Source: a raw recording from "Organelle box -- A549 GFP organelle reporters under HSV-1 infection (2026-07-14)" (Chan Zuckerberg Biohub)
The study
Live A549 human lung adenocarcinoma cells, each well carrying one GFP-tagged organelle marker, are left uninfected or infected with mCherry-tagged herpes simplex virus 1 (HSV-1) at MOI 3 and imaged on a spinning-disk confocal.

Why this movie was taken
It is one field of many in a collection pairing organelle reporters with infection; it was not chosen for what it shows. This is an infected field, well D1. Top left: GFP-tagged NCLN, an endoplasmic reticulum marker (maximum projection, which may not span the whole cell depth). Top right: label-free phase, one plane. Bottom left: the virus's mCherry, which fills infected cells, one plane. Bottom right: Hoechst (DNA), one plane. Six frames, at 0, 3, 6, 9, 12 and 15 h after virus was added; 0.351 µm per pixel. Cells can move, divide or detach unseen between frames. Fluorescence is reduced in size, with gamma 0.7 and fixed contrast; the brightest parts can saturate. Bleaching, drift and focus are uncorrected. Uninfected fields (wells A1, B1) were filmed with the same marker.

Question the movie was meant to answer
Do the NCLN-GFP signal, cell shape, nuclei and viral mCherry change over 15 h after virus is added, and if so when and in which cells?

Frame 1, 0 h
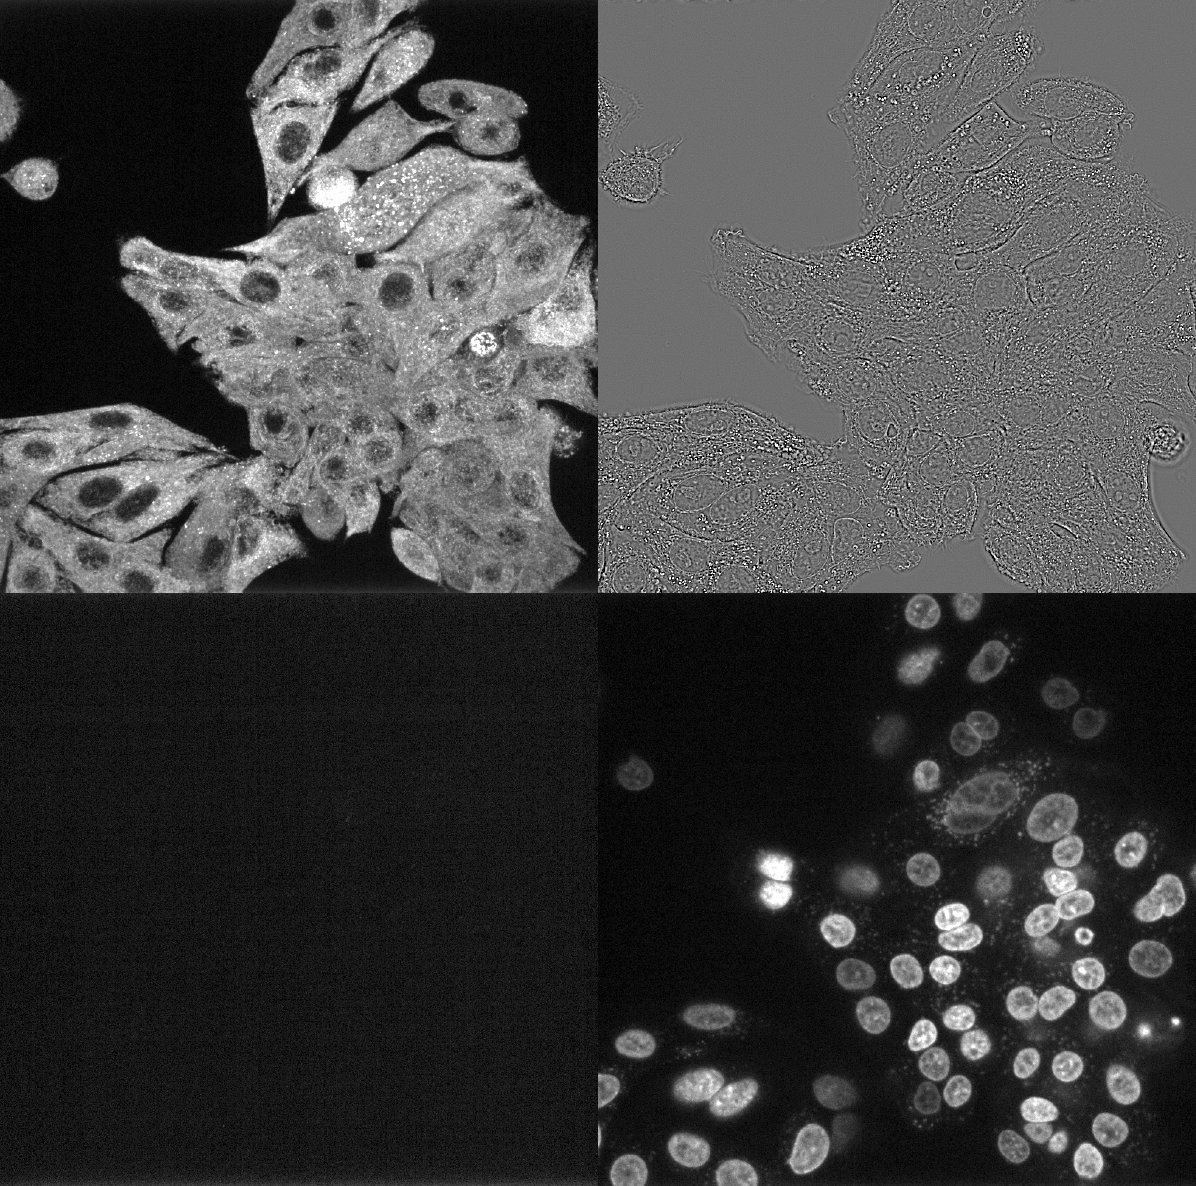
These are A549 lung carcinoma cells growing as a tight epithelial island with spindle-shaped cells at its edges. Each carries GFP on NCLN (nicalin), an ER membrane protein that other work places in a complex at the translocon, where many multi-spanning membrane proteins are made. The marker fills the cytoplasm out to the margins and leaves most nuclei as dark ovals; where ER lies over or under a nucleus, the projection fills the oval in. Levels differ between neighbours, and some cells hold bright puncta of unknown identity, so each cell is best compared with itself.

HSV-1 is known to deliver its genome to the nucleus, replicate there, and draw on the ER to make its envelope glycoproteins. The experiment asks whether this load alters the ER, nuclei or cell shape.

At 0 h the mCherry channel is at background, as expected before viral genes are expressed; it cannot show which cells virions have reached. Cells are spread and adherent, and most nuclei are smooth ovals with textured chromatin. One very large cell holds two apposed nuclei. A few cells are already in trouble: a small body packed with bright NCLN clumps over compact DNA, and a rounded cell at the island's right edge beside condensed DNA fragments, are probably dying. That is too early to blame on the virus.

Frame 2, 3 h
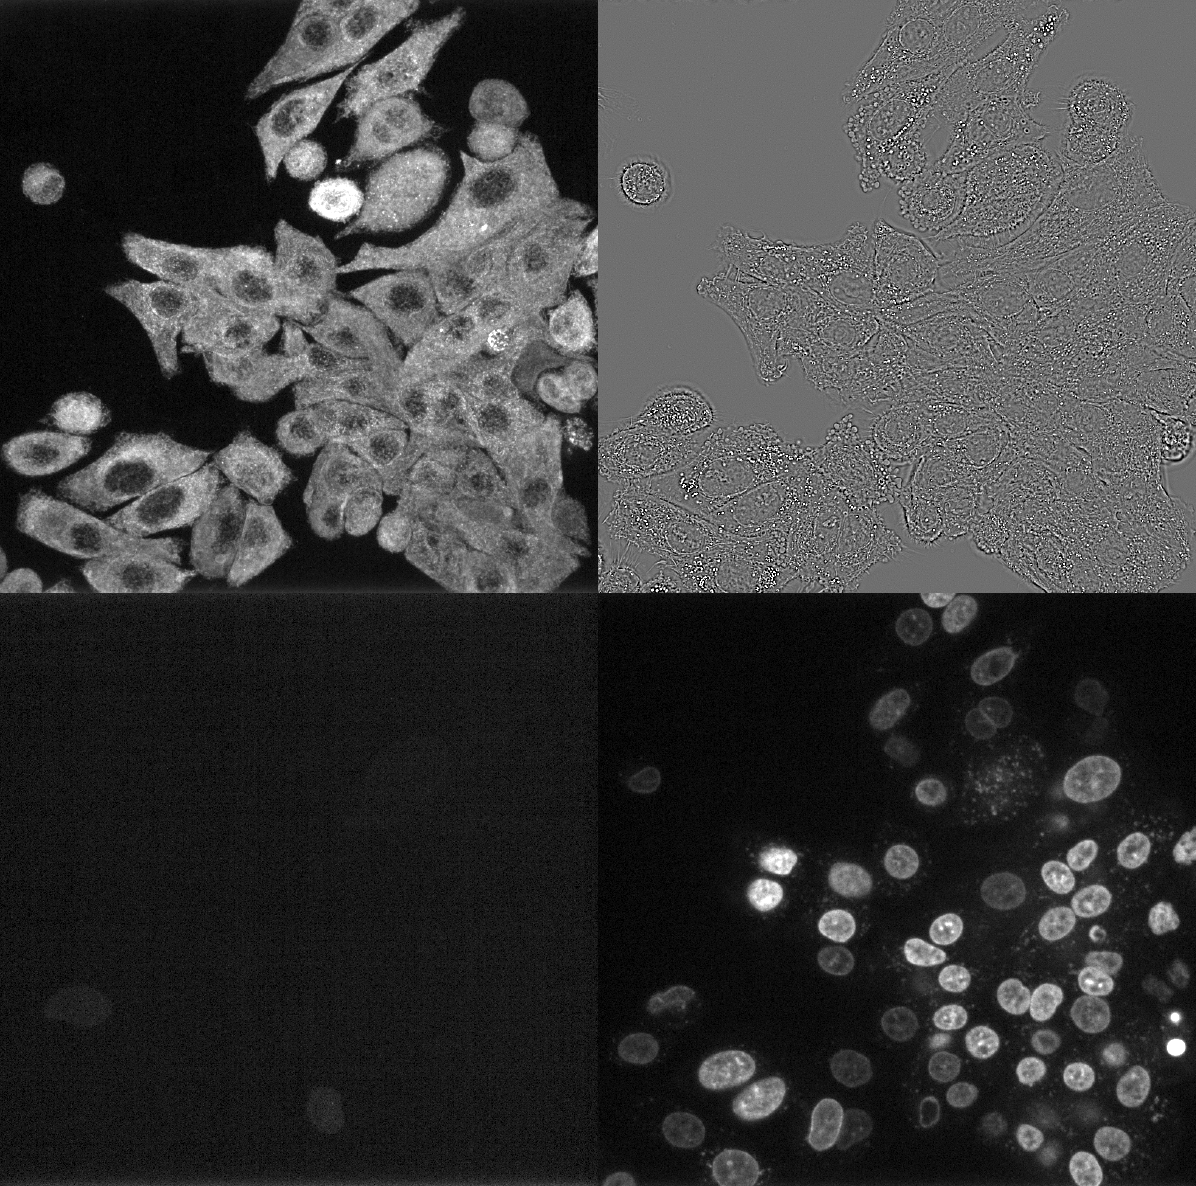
Viral gene expression is now detectable in a few cells, while a wider group of cells is losing its spread shape. Faint mCherry fills two: a rounded cell beside the lower-left group, whose nucleus is now crumpled, and one at the island's lower edge, where Hoechst outlines a small nucleus as a thin rim. HSV-1 is known to push host chromatin to the nuclear edge as it replicates, but at 3 h one optical plane cannot establish that here.

Marginal cells retract and open gaps between neighbours, including many without detectable mCherry. The giant binucleate cell contracts into a thick oval and its nuclei leave the Hoechst plane, probably lifted by rounding. The area covered by cells falls about 6%, whereas two uninfected fields spread by about 10-15% over the same 3 h. Shared handling or light stress is therefore an unlikely sole cause; infection still below mCherry detection, or another effect of the inoculum, is likelier, though the uninfected fields started sparser.

NCLN still fills the cytoplasm and spares nuclei. Its puncta in the giant cell become fewer roughly in proportion to its shrinking area, and rounded cells look brighter partly because the projection stacks more ER. This is not yet evidence of ER remodelling.

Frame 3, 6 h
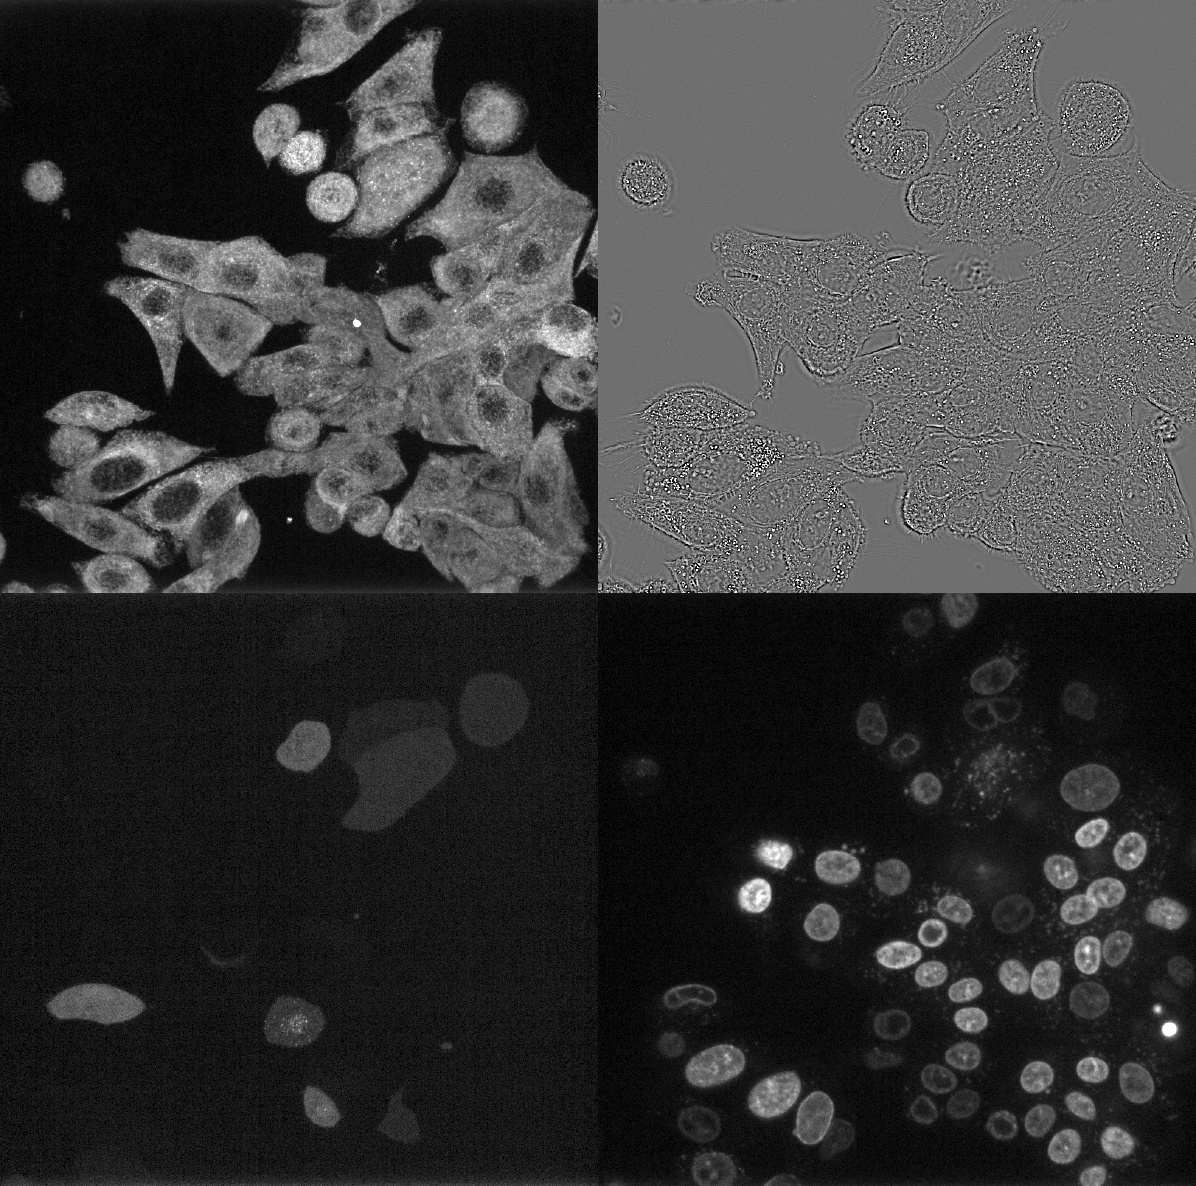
Viral gene expression spreads from two cells to about eight, with a few more at the edge of detection, and at very different levels, as expected if cells are infected or start expression asynchronously. Both early cells brighten. New mCherry appears in a rounded cell beside the giant cell's upper neighbour, in a large round cell on the island's upper right, in a rounded cell at the island's lower-left margin that also holds mCherry puncta, in a small cell at the lower margin, and faintly in the giant cell and its upper neighbour.

Chromatin remodelling already follows expression: seven of eight scored nuclei in positive cells carry Hoechst as a rim around a dim interior, against 7 of 47 in negative cells, a fraction like that in uninfected fields. The early cells, the punctate cell and the upper neighbour's paired nuclei all show it, which supports growing replication compartments pushing chromatin outward. One interior cell barely above background also has a hollow nucleus.

Shape follows mCherry poorly cell by cell: the lower-left early cell re-flattens into a lens while brightening, some rounded cells stay negative, and a negative neighbour stretches a bridge to the island. Yet the cell layer as a whole keeps contracting while uninfected fields keep spreading, so retraction belongs to the infected well even though single cells can reverse it.

NCLN stays distributed, but its signal summed over the field is about 39% below 0 h, while uninfected fields stay within about 12% of theirs. Positive and negative cells dim alike, so mCherry does not mark the loss.

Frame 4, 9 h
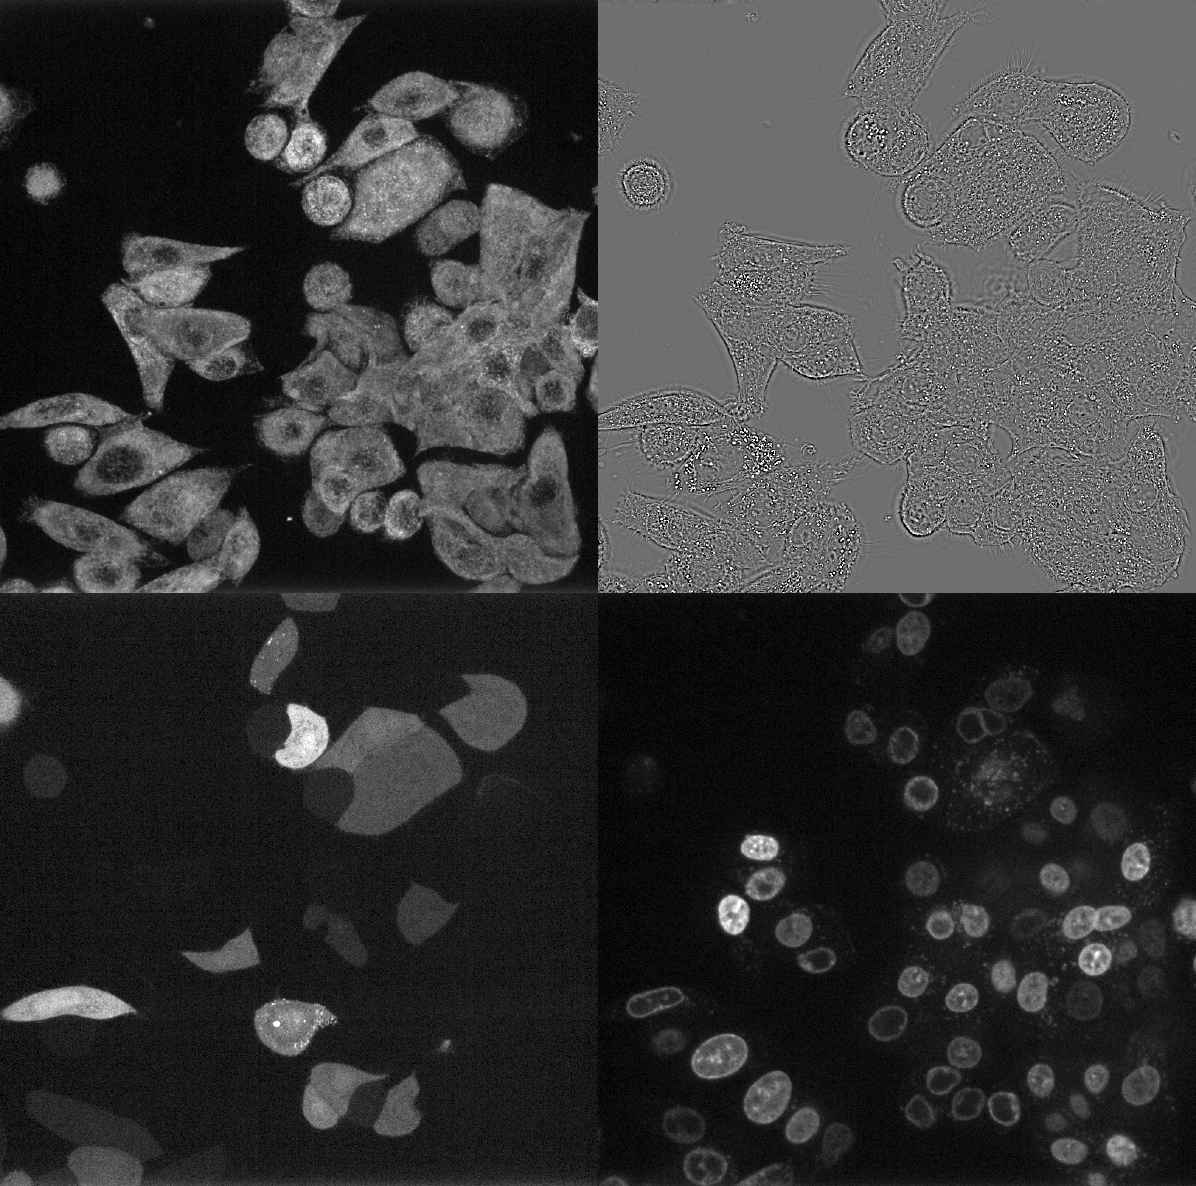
Viral gene expression is now both spreading and strengthening. Roughly twenty-two cells carry mCherry, against about eight at 6 h, and the earlier positives have brightened, most strongly the cell pressed around a dim rounded neighbour above the giant cell. New, mostly fainter positives lie inside the island, in the left group and along the lower margin. That is probably late-starting expression from the original inoculum; secondary spread cannot be excluded.

Nuclei follow this timing: 13 of 17 scored nuclei in positive cells now show a Hoechst rim around a dim interior, against 3 of 36 in negative cells, consistent with replication compartments displacing chromatin. The newly positive cell at the left group's edge and the punctate mCherry cell are clear examples. The lens cell's crumpled nucleus is longer and smoother, so that deformation was not terminal.

Adhesion still does not track mCherry cell by cell. The largely negative left group separates from the island and the bridging cell retracts, while the positive round cell above the island spreads against its neighbour. NCLN still reaches through most positive cells without collapsing, but keeps dimming in positive and negative cells alike, and in two small rounded positive cells at the lower margin it now looks granular.

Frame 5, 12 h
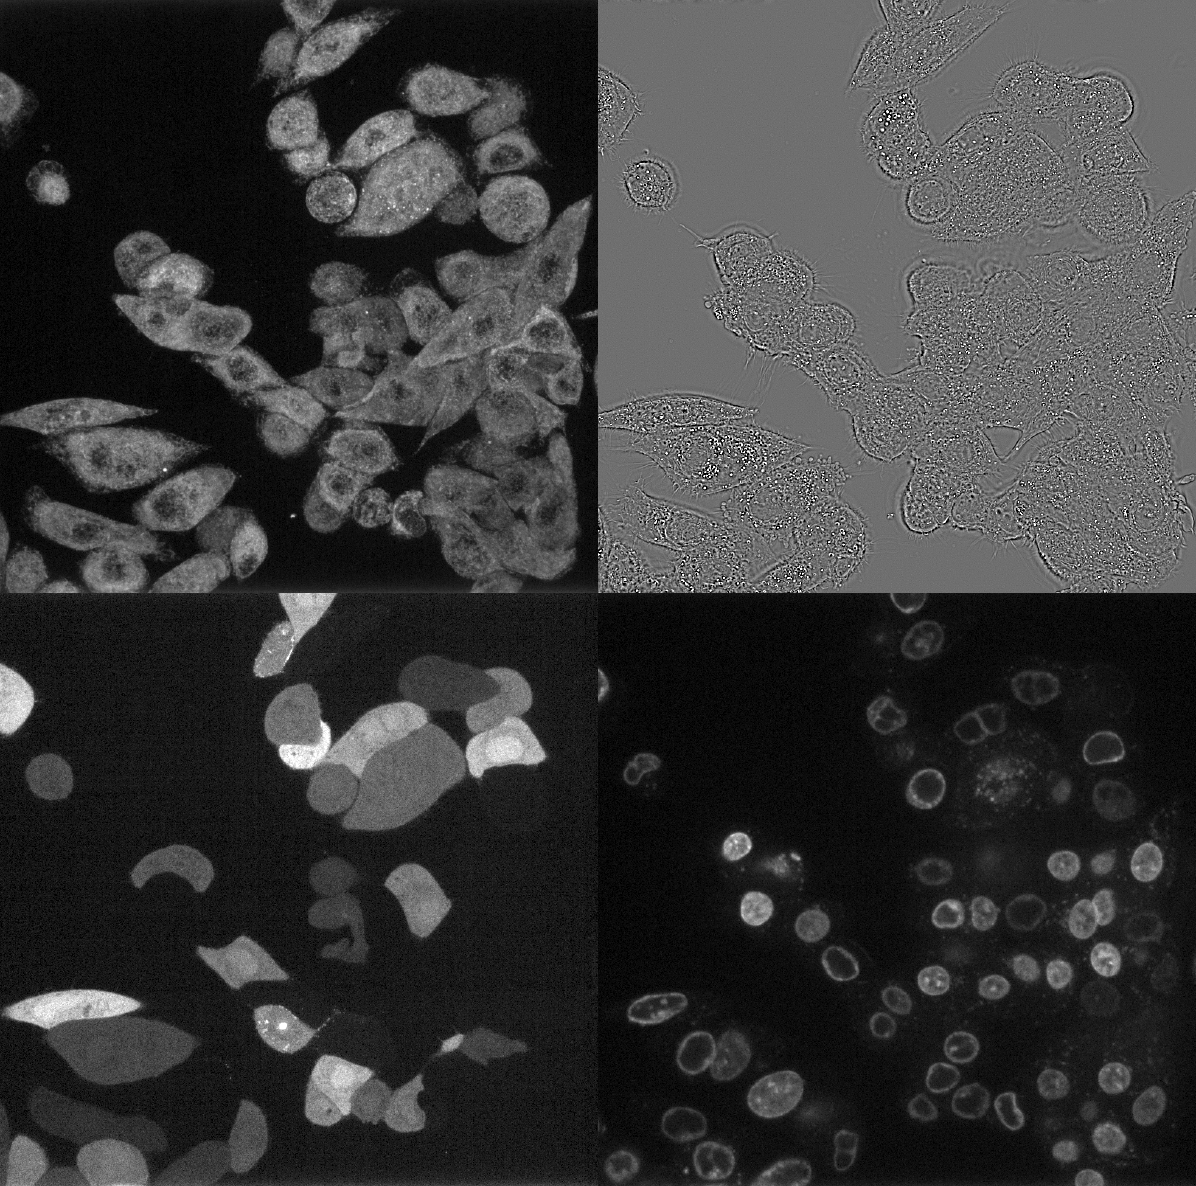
Viral expression is now widespread: about thirty cells carry clear mCherry, against about twenty-two at 9 h, with a few more barely above background, and most earlier positives are brighter. The rounded cells beside the giant cell and beside the brightest crescent-shaped cell brighten clearly. Late expression from the inoculum and secondary spread both fit. The island's right side remains negative, with textured nuclei.

In 21 of 28 scored positive cells, but only 1 of 23 negative ones, the nucleus is a hollow Hoechst rim, consistent with growing replication compartments. In the left group, a newly positive cell's nucleus looks clumped and irregular; death, mitosis or a nucleus partly out of the plane could explain it.

Two small, positive, rounded cells at the island's lower margin are now strongly mottled in NCLN. The largest dark void in one lies over its indented, rimmed nucleus, so part of it is ordinary nuclear exclusion; vacuolation or dying may account for the rest. Most positive cells keep filled cytoplasm, although NCLN goes on dimming, including across the flat, negative right side.

A positive cell with a rimmed nucleus now helps reconnect the left group to the island, while negative island cells narrow, so adhesion still does not track mCherry.

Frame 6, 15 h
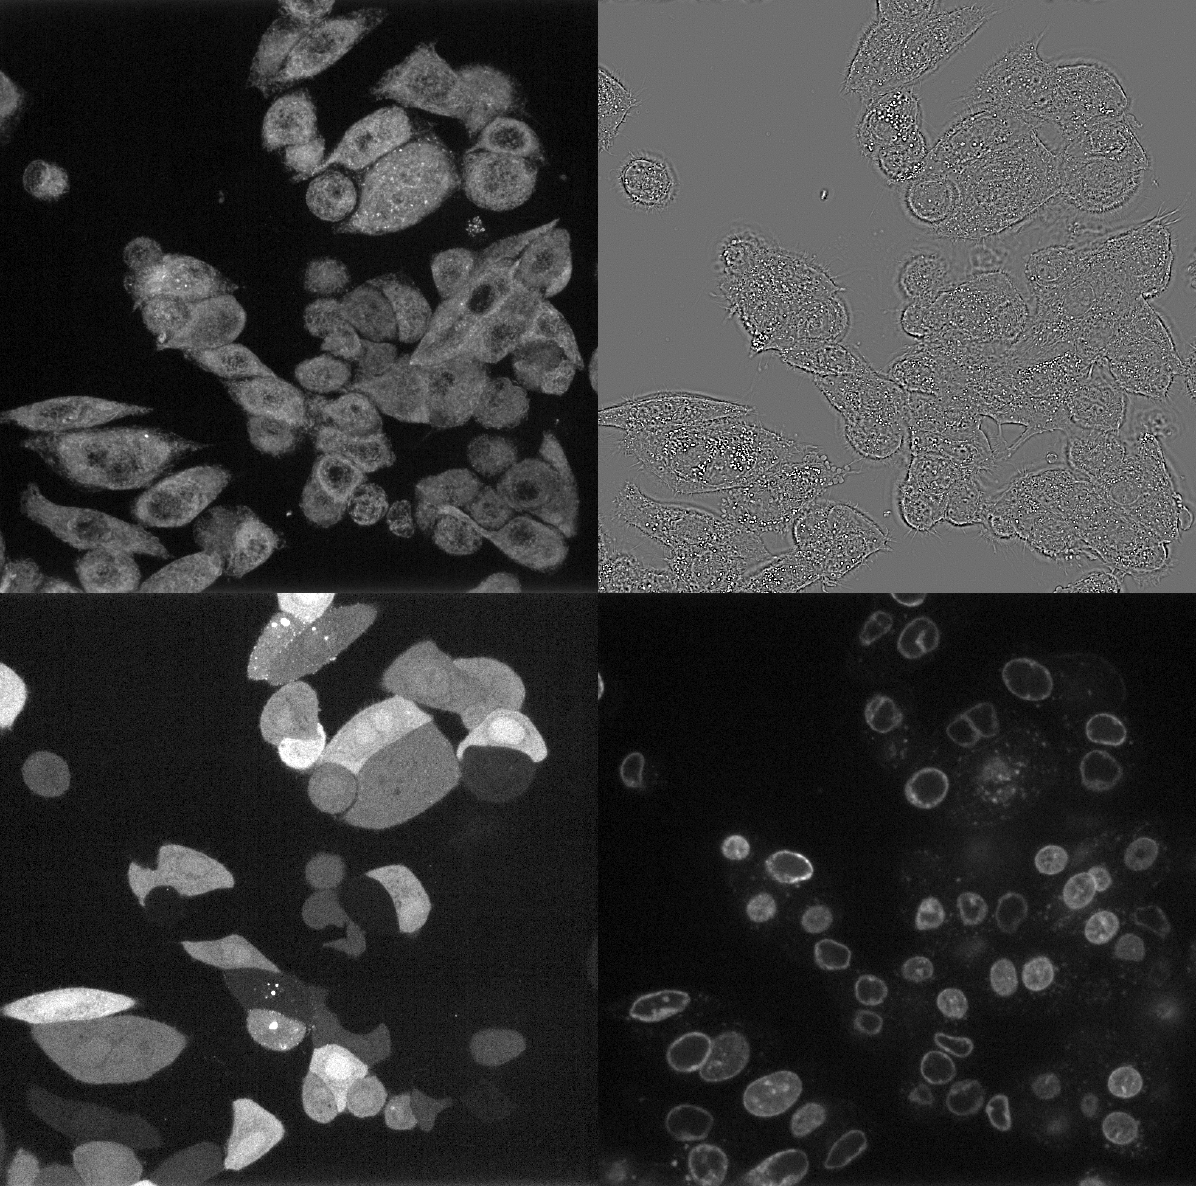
Viral expression continues to spread, but more slowly: about thirty-five cells now carry clear mCherry, against about thirty at 12 h. Several cells that were barely above background at 12 h strengthen, including the spindle cell beside the punctate cell at the top and a cell with bright mCherry puncta beside the lower punctate cell. Secondary spread is possible on this timescale; in human fibroblasts, probable secondary waves came near 8 and 11 h [PMC6570482]. Contact says little here, because most cells still negative at 12 h already lay within about 14 µm of a positive one. The island's right side stays almost wholly negative.

Nuclear remodelling tracks expression: the rounded cell right of the giant cell becomes clearly positive as its textured nucleus becomes rimmed, and the upper positive cell's lobed nucleus becomes a smooth rimmed oval. The left group's clumped nucleus now appears as a rimmed oval in a brighter cell, which favours infection over death or mitosis.

NCLN still fills most positive cells, but its signal summed over the field is about 60% below 0 h, while uninfected fields stay within about 13% of theirs. The mottled lower-margin cells persist, one much smaller, while a small negative cell beside the giant cell disappears, with granular NCLN fragments nearby; it probably died or detached. Other positive cells spread, so infection does not impose one shape by 15 h.

